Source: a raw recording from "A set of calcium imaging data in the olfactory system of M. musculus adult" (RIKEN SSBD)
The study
In vivo two-photon GCaMP imaging of the adult mouse olfactory system (sensory neuron cell bodies, their axon terminals in glomeruli, and mitral/tufted cells), comparing activity during nasal airflow and during odors at several dilutions.

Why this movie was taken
It is one recording of many, made to follow activity across single sniff cycles; nobody chose it for what it shows, and it may be uneventful. A tracheotomized mouse gets artificial sniffing, one cycle per 0.6 s (inferred), and a 12 s exposure to guaiacol 1:1000 (read from the file label). GCaMP3 (brighter when calcium rises) is in mitral/tufted cells, probably dendrites in glomeruli (inferred). Odor onset, about 55 s, is inferred, not recorded; there is no breathing trace. Both panels show the same 425 x 24 µm strip. Top: gray fluorescence. Bottom: dF/F against the 48-53 s mean, blurred 4 µm, detector offset not subtracted: black no change, red +30%, yellow +80%, white +150% or more, blue -25%, cyan -50%. 277 frames, 0.101 s apart (each the mean of 3 scans), cover 48.0-75.8 s of an 81 s recording. No motion or bleaching correction. No structure is labeled.

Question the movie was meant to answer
Does fluorescence in the strip change around the odor exposure, where and when, and does it follow the sniff cycle?

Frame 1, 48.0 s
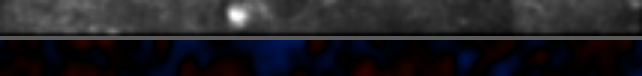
The strip crosses the mouse olfactory bulb, where mitral and tufted cells carry the GCaMP3 that reports their calcium. Each of these output neurons normally sends an apical dendrite into one glomerulus, where axons of sensory neurons sharing a single odorant receptor release glutamate. The resulting depolarization and spiking open calcium channels in the dendrite, while periglomerular and granule cell inhibition limits and times the response. Because airflow delivers odor in pulses and also stimulates many sensory neurons mechanically, mitral/tufted activity tends to lock to the sniff. Here a pump sets that rhythm, and guaiacol should test which glomeruli receive input above the airflow drive, and whether others are suppressed.

At present, about 7 s before the inferred odor onset, the tissue is at rest. Faint, mottled fluorescence probably comes from intermingled dendrites, and one compact body about 11 µm across is far brighter, possibly a tufted or other cell soma with high indicator or calcium. dF/F is a weak patchwork around zero. The bright body itself is at its mean, while the adjoining tissue dips by about 5% over roughly 30 µm. This may be a low phase of spontaneous or sniff-driven activity, or noise; one frame cannot separate them.

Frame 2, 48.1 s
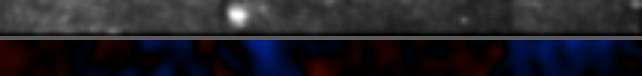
Mitral/tufted output is still at its pre-odor level, with no clear response. The main change is a shallow drop of about 5% across roughly 70 µm near one end of the strip, where dF/F was close to zero a tenth of a second earlier. That is about the width of a glomerulus (median effective diameter about 78 µm in the mouse [PMC12686850]). The drop starts at a step in resting fluorescence, and the step flattens as the patch dims, so it is more likely the edge of a glomerulus than a scan boundary; dendrites sharing that glomerulus may be dimming together between airflow pulses. GCaMP3 can unload with a time constant near 150 ms [PMC4429559], so a few percent in 0.1 s is within reach of calcium clearance, though slight tissue movement in depth or noise is just as plausible from a single step.

The dip beside the bright body deepens to about 7%, and the body itself again stays at its mean, so the low signal belongs to adjoining processes rather than to that cell. Whether either dip returns every 0.6 s will test sniff locking.

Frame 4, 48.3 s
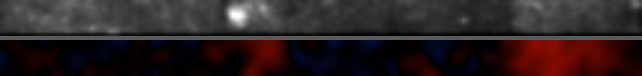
Two groups of mitral/tufted processes are probably being excited together before any odor arrives, as expected if an airflow pulse stimulates sensory neurons mechanically. The same roughly 70 µm patch that had dipped below its mean climbs in two successive steps to perhaps +15-20%, and the tissue just beside the bright body follows, brightening over about 25 µm, while most of the strip stays near zero. Glutamate released in particular glomeruli would depolarize their dendrites and raise calcium over 0.1-0.2 s, a plausible pace for GCaMP3.

Because the reference averages several sniffs, the earlier dips are better read as possible troughs of a cycle than as inhibition. The graded rise and its match to both dips make random noise less likely. The bright body and small spot hold position, arguing against large sideways movement but not against motion in depth. A fall and return near 48.9 s would support sniff locking.

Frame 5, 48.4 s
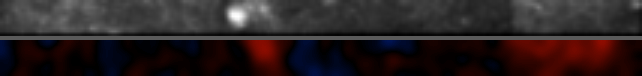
The mitral/tufted processes in the roughly 70 µm patch have probably passed their calcium peak, while those beside the bright body remain elevated. The large patch is still above its mean but has slipped from about +13% to +10%, mostly in the half nearest the step in resting fluorescence. The narrower group holds at about +10%, with its centre near +18%. If a brief airflow pulse drove both, glutamate input would now be waning, and pumps and buffers would be clearing dendritic calcium, with GCaMP3's own release of calcium stretching the decline over the next frames.

The difference between the two groups could mean that separate glomeruli have different timing, but a single step this small is close to the frame-to-frame flicker. A shallow dip just beyond the narrower group has persisted and deepened slightly. Lateral inhibition is possible there, though noise or a slight tissue shift could do the same.

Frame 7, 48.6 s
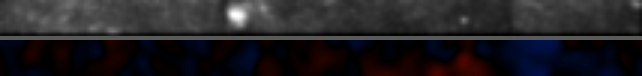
Both groups of mitral/tufted processes have lost their raised signal, as would be expected if an airflow pulse had ended and dendritic calcium were being cleared. The narrow group beside the bright body is back at its mean. The roughly 70 µm patch falls evenly from about +10% through +3% to -3%, lowest in the half nearest the step. Its low-high-low sequence since 48.1 s takes about 0.5 s, compatible with one 0.6 s sniff, but one cycle cannot establish locking.

The speed suits GCaMP3, because zero here is the mean over several sniffs: the signal only has to swing by some 15 percentage points, not clear completely. Tissue across the step rises slightly as the patch falls, and a small spot there becomes clearer. That spot could be an active process, or could be nudged into focus by the heartbeat, by the mouse's own breathing through the tracheotomy, or by suction from the pump. Neither heartbeat nor breathing need follow the pump, so a repeat at 0.6 s would favor airflow-driven input.

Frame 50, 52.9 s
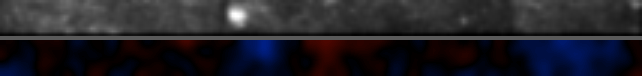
The mitral/tufted processes are still in the same pre-odor rhythm and show no lasting rise or fall since 48.6 s. Within the latest cycle, the roughly 70 µm patch climbs from about -10% to +5% in 0.1 s, stays raised for two more frames, then sinks below its mean over about 0.2 s. The tissue beside the bright body rises in the same step and falls with it. Over these seconds both groups repeat the swing about every 0.60 s, from roughly -7% to +6%, so noise is excluded and sniff locking is well supported, presumably through airflow-driven glutamate input. The mouse's own breathing, which bypasses the nose, would be unlikely to keep exactly the pump's period. The large territory on the other side of the bright body shows no such rhythm, so airflow drive is selective.

The tissue just beyond the narrow group runs roughly opposite, but by only a few percent, which could be weak alternating inhibition or out-of-focus signal. The bright body and the tissue between the groups change by only 1-2% through the cycle, and sideways shift is below about 0.1 µm. Movement is therefore unlikely to be the main cause, although motion in depth is not measured directly.

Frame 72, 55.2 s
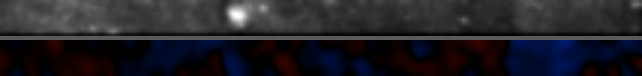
The mitral/tufted processes still appear to follow the airflow cycle, with no clear guaiacol response at the inferred onset. In the latest cycle, the roughly 70 µm patch sinks to about -10%, jumps just above its mean within about 0.1 s, then falls again, peaking lower (about +2-3%) than in earlier cycles. The group beside the bright body rises in that same step.

That narrow group averages about +12%, against +5-9% before, and reaches +25% at a small spot that may be a dendrite or small process. Odor-driven glutamate might add to the airflow input, but the rise begins at 54.9 s, slightly before the uncertain onset, and is nearly gone within 0.3 s. An isolated speck near the step also brightens to more than twice its usual level for two frames. It does not do so every cycle, so it may be an active process or a brief shift in depth. Growth over the next sniffs would favor odor.

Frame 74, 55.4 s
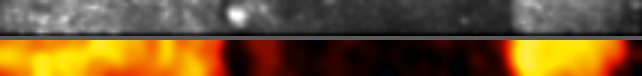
Guaiacol has very probably reached the nose and is strongly driving mitral/tufted dendrites in selected glomeruli. Calcium signal in the roughly 70 µm patch goes from below its mean to about +35-40% and then about +80% within 0.2 s, far beyond its earlier swings. A territory about 150 µm wide on the other side of the bright body rises in the same two frames, to about +65%, though it stayed near zero before. Mottled, thread-like processes emerge there as sensory axons release glutamate. A weaker seam divides this territory, and it is wider than most single glomeruli (median effective diameter about 78 µm [PMC12686850]), so it probably holds dendrites of two or more.

The tissue between them stays near zero and the bright body hardly changes, so movement in depth cannot explain this rise. The patch's response stops sharply at the step, as expected at a glomerular border. The narrow group beside the body rises only slightly and starts a frame later, so its brief brightening just before was probably not the odor response starting. The shared start suits one inhalation pulse; sniff locking during odor is still untested.

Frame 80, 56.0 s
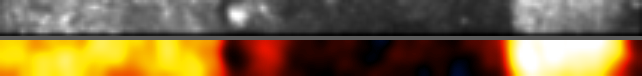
Guaiacol-driven glomeruli are now responding with different time courses. In the roughly 150 µm territory, mitral/tufted dendrites follow the sniff: calcium signal peaks near +75%, falls to about +40% by 55.8 s, then returns to about +80% by 56.0 s. This second rise comes about 0.6 s after the first, so a fresh odor pulse probably renews glutamate release after calcium has partly cleared. The signal halves in about 0.3 s, a reasonable pace for GCaMP3, and the tissue around stays flat, so movement in depth need not contribute.

The 70 µm patch instead keeps climbing, to about +140% on average at 55.8 s and +150% or more in its brightest parts, and barely changes by 56.0 s. Stronger receptor input, or glutamate shared among its dendrites, could sustain depolarization while slow indicator decay bridges sniffs. The raw fluorescence, which is not saturated, shows no ripple there either, so the scale's ceiling is not hiding one.

The narrow group reaches about +26%, up to +40% in its brightest part, by 55.6 s, dips to about +13% and rises again. That is about three times its usual pre-odor peak, so it probably responds to guaiacol too. The bright body remains largely unresponsive.

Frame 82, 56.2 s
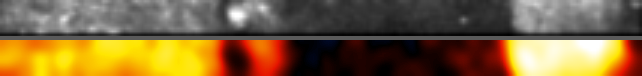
The processes beside the bright body are probably on a delayed schedule within the odor-driven sniff. Their calcium signal goes from about +22% to +33% and then +36% in 0.2 s, more than +50% at the brightest point, while the roughly 150 µm territory has already peaked and starts to slip, mainly at its end farthest from the bright body. A lag of about 0.1 s also appeared one cycle earlier, and this group now exceeds both that peak and its pre-odor swings, which strengthens the case for a guaiacol response.

Weaker receptor input could take longer to depolarize these cells, or early inhibition could hold them back. In other recordings, mitral cells tend to fire later in the sniff than tufted cells, but cell type is unknown here.

The 70 µm patch has begun to fall even as the territory passes its peak. It is down about a tenth from its maximum at 55.8 s, with no sniff ripple, so its depolarization bridges the sniffs but may already be weakening. The bright body and the tissue between the two large responding territories remain near zero.

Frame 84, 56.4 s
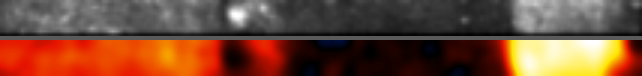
Mitral/tufted dendrites in the roughly 150 µm territory are probably clearing calcium between odor pulses. Their signal falls in two graded steps, from about +75% to +55-60% and then +40%, reaching a low about 0.6 s after the one at 55.8 s. A second rise and fall at the sniff interval strengthens the case that guaiacol input is sniff-locked. The bright body and nearby specks keep their form, so movement in depth need not explain much of this drop. The end nearest the body holds more signal, perhaps because a separate glomerulus there decays later.

The narrow group peaked later but falls over the same two frames, to about +23%, so its delay applies to the rise more than to the decline.

The 70 µm patch slips only to about +120%, continuing the smooth decline that began at 55.8 s. It now lies below the scale's ceiling, so a proportional drop like its neighbor's would be visible. Its dendrites probably stay depolarized between pulses, with drive beginning to wane; slow clearance or a nearly saturated indicator could also flatten it.

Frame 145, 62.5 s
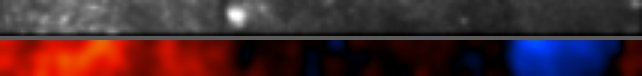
The most strongly driven glomerulus has fallen silent, although guaiacol input continues elsewhere. Mitral/tufted dendrites in the roughly 70 µm patch lose their calcium signal over about 2 s, crossing the pre-odor mean near 58.5 s. The drop comes in steps: it is fastest, about 9 points per tenth of a second, while each new pulse is raising the neighboring territory, and slows to about 3 in between. From about 60 s the patch stays near -14%, with parts near -25%, and almost without its pre-odor swing. The baseline included airflow-driven calcium, so this probably reflects loss of both odor and airflow drive. Strong odor can inactivate sodium channels in sensory neurons and limit their spiking [PMC6045664]; adaptation, presynaptic or lateral inhibition, or block in the mitral/tufted cells could also contribute. Bleaching or movement is unlikely, because neighboring tissue stays near zero.

The roughly 150 µm territory still follows every sniff, but its peaks shrink from about +80% to +49% and its troughs from +40% to +12%, most of it by about 61 s, which suggests partial adaptation. The narrow group beside the bright body also keeps its rhythm while its peaks decline from about +37% to +12%, so adaptation or inhibition there need not depend on a large initial signal.

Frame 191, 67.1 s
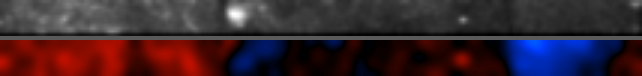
Guaiacol is probably still driving the roughly 150 µm territory with each sniff, near the inferred end of the exposure. In the latest cycle its mitral/tufted dendrites rise from about +10% to +42% in 0.2 s, peak at 66.8 s, and decline to about +17% by 67.1 s. Since 62.5 s the peaks have eased only from about +48% to +42% and the troughs hardly at all, so adaptation there has nearly levelled off: each airflow pulse still evokes glutamate release, and calcium largely clears between pulses. The fall at 67.1 s belongs to this cycle and does not show odor offset.

The 70 µm patch stays near -14%, deepest about -25%, with little sniff modulation, as expected if adaptation, depolarization block or inhibition lasts while odor remains. The narrow group beside the bright body has lost its odor increase and now swings from about -6% to +5%, nearly the size of its pre-odor swing, so airflow may still drive it. The isolated speck near the step is dimmest when the territory peaks, which could mean a slight cyclic shift in depth, but the tissue around it changes by 1% or less, so the larger swings are not movement.

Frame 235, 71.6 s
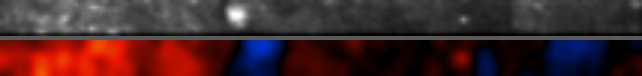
Guaiacol has probably been switched off, yet the territory and the silent patch respond to that change in opposite ways. In the roughly 150 µm territory the sniff at 67.4 s still peaks at about +41%, and the next, at 68.0 s, at only +31%. This sudden step comes about 12.7 s after the first response, close to the 12 s exposure. Its mitral/tufted dendrites then keep peaking near +30% and clearing to about +6%. Airflow alone barely moved this territory before odor, so guaiacol left in the tubing or nasal mucus may still reach its receptors, unless odor has sensitized the airflow response.

The 70 µm patch is starting to recover. Small sniff-timed rises reappear near 69.8 s and grow with each cycle, until at 71.6 s the half nearest the step reaches its pre-odor mean. Recovery from sensory adaptation or block, or weakening inhibition, could restore its drive; repeated, growing rises make movement in depth unlikely.

The narrow group beside the bright body rises briefly to about +13% at 67.4 s, then sinks to about -10%, with parts near -20%, and almost stops swinging. This suggests lost airflow drive or lasting inhibition, and shows that recovery differs between groups.

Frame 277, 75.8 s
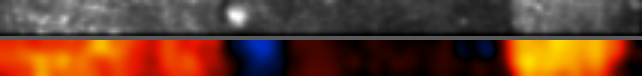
The most strongly driven glomerulus has recovered, and mitral/tufted dendrites in the roughly 70 µm patch again respond to each sniff. Their peaks climb sniff by sniff, from the pre-odor mean at about 71.6 s to +16% at 72.9 s, +46% at 74.1 s and +60% at 75.2 s. In the last full cycle the signal falls from about +60% to +20% in 0.3 s, then climbs to about +65% in two frames, rising with the roughly 150 µm territory or up to 0.1 s ahead of it. These peaks far exceed the patch's pre-odor swing, so restored airflow drive alone is unlikely. Probably guaiacol is washing out, and a lower concentration now excites sensory neurons that the full dose had adapted or blocked. Rebound from inhibition or a sensitized airflow response could also contribute. The territory's own peaks regrow only from about +33% to +45%.

The deep fall shows that calcium and GCaMP3 can largely clear here between sniffs, so slow clearance explains the early sustained signal less well than lasting depolarization or indicator saturation. Near-zero tissue across the step argues against movement as the main cause. The narrow group beside the bright body remains near -10%, with parts near -20% and almost no sniff swing, so it has not regained even its airflow drive.

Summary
In the olfactory bulb, airflow pulses carry odor to sensory neurons, whose glutamate release drives mitral/tufted dendrites, probably glomerulus by glomerulus. Before odor (48.0-55.2 s), GCaMP3 showed small swings, under 10% either way on average, every 0.60 s in a roughly 70 µm patch and a narrow group beside the bright body, probably airflow-driven. Between 55.2 and 55.4 s, guaiacol very probably arrived: the patch and a roughly 150 µm territory, probably two or more glomeruli, rose together to about +80% and +65%, while the tissue between them stayed near zero. The patch peaked near +140% at 55.8 s without sniff ripple, then fell, crossing its baseline at about 58.5 s and staying near -14% to about 70 s, probably through sensory adaptation, depolarization block or inhibition. The territory kept cycling, with peaks settling from about +80% to +42%, then dropping to +30% at 68.0 s, when odor probably stopped. The patch began to swing again near 69.8 s and grew sniff by sniff to about +65% at 75.8 s, perhaps as falling concentration released it from block. The narrow group responded more weakly and about 0.1 s later, returned to its pre-odor level, and fell below it after the odor. Three other recordings of the same strip show the same sequence.

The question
Yes: odor-related change is clear, although its exact trigger is inferred. Fluorescence rises abruptly in two regions at 55.25-55.35 s, one region reverses by 58.5 s, and both are raised at 75.8 s. Sniff following is clear in the territory, with a 0.60 s period from onset to the end. The patch follows the sniff weakly before odor and strongly at the end, but hardly at all during its peak and silence; its collapse does come in sniff-timed steps. The narrow group follows before and during odor and loses the rhythm afterward. The answer is partial because there is no breathing trace or recorded odor valve, so neither phase nor true latency is known. The drop in the territory's peaks about 12.7 s after onset fits a 12 s exposure, and responses outlast it. Sideways movement is under 1 µm and neighboring tissue stays nearly flat, so movement is a minor concern, though depth was not measured.

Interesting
1. The most strongly driven patch went silent, then recovered, while its neighbor kept responding. It fell fastest while each new odor pulse was exciting that neighbor, as if every pulse deepened the shutdown. Sensory neurons with a high-affinity receptor may enter depolarization block at this dose. Lateral inhibition is a rival: in awake mice, nearly half of mitral/tufted glomeruli respond less once concentration passes an optimum, especially sensitive ones [PMC11908152]. The sequence is clear; the cause is a guess. Imaging sensory axon terminals during a dilution series would separate block from bulbar inhibition.

2. The territory did not simply decay. Its peaks stayed near +30% at 68-70 s, then grew to about +45% by the end, when the patch was also active. Residual odor, altered inhibition or a sensitized airflow response could explain this. The regrowth is clear, its source uncertain. A photoionization detector and longer clean-air recording would test it.

3. After the odor the narrow group fell to about -10%, with parts near -20%, and lost its sniff swing almost completely, still at 75.8 s. Loss of rhythm together with level suggests lost airflow drive or lasting inhibition. It starts the next recordings bright again, and correcting for sideways shift leaves the drop, but a shift in depth is not excluded. Volumetric imaging, a calcium-insensitive marker and local GABA blockers would help.

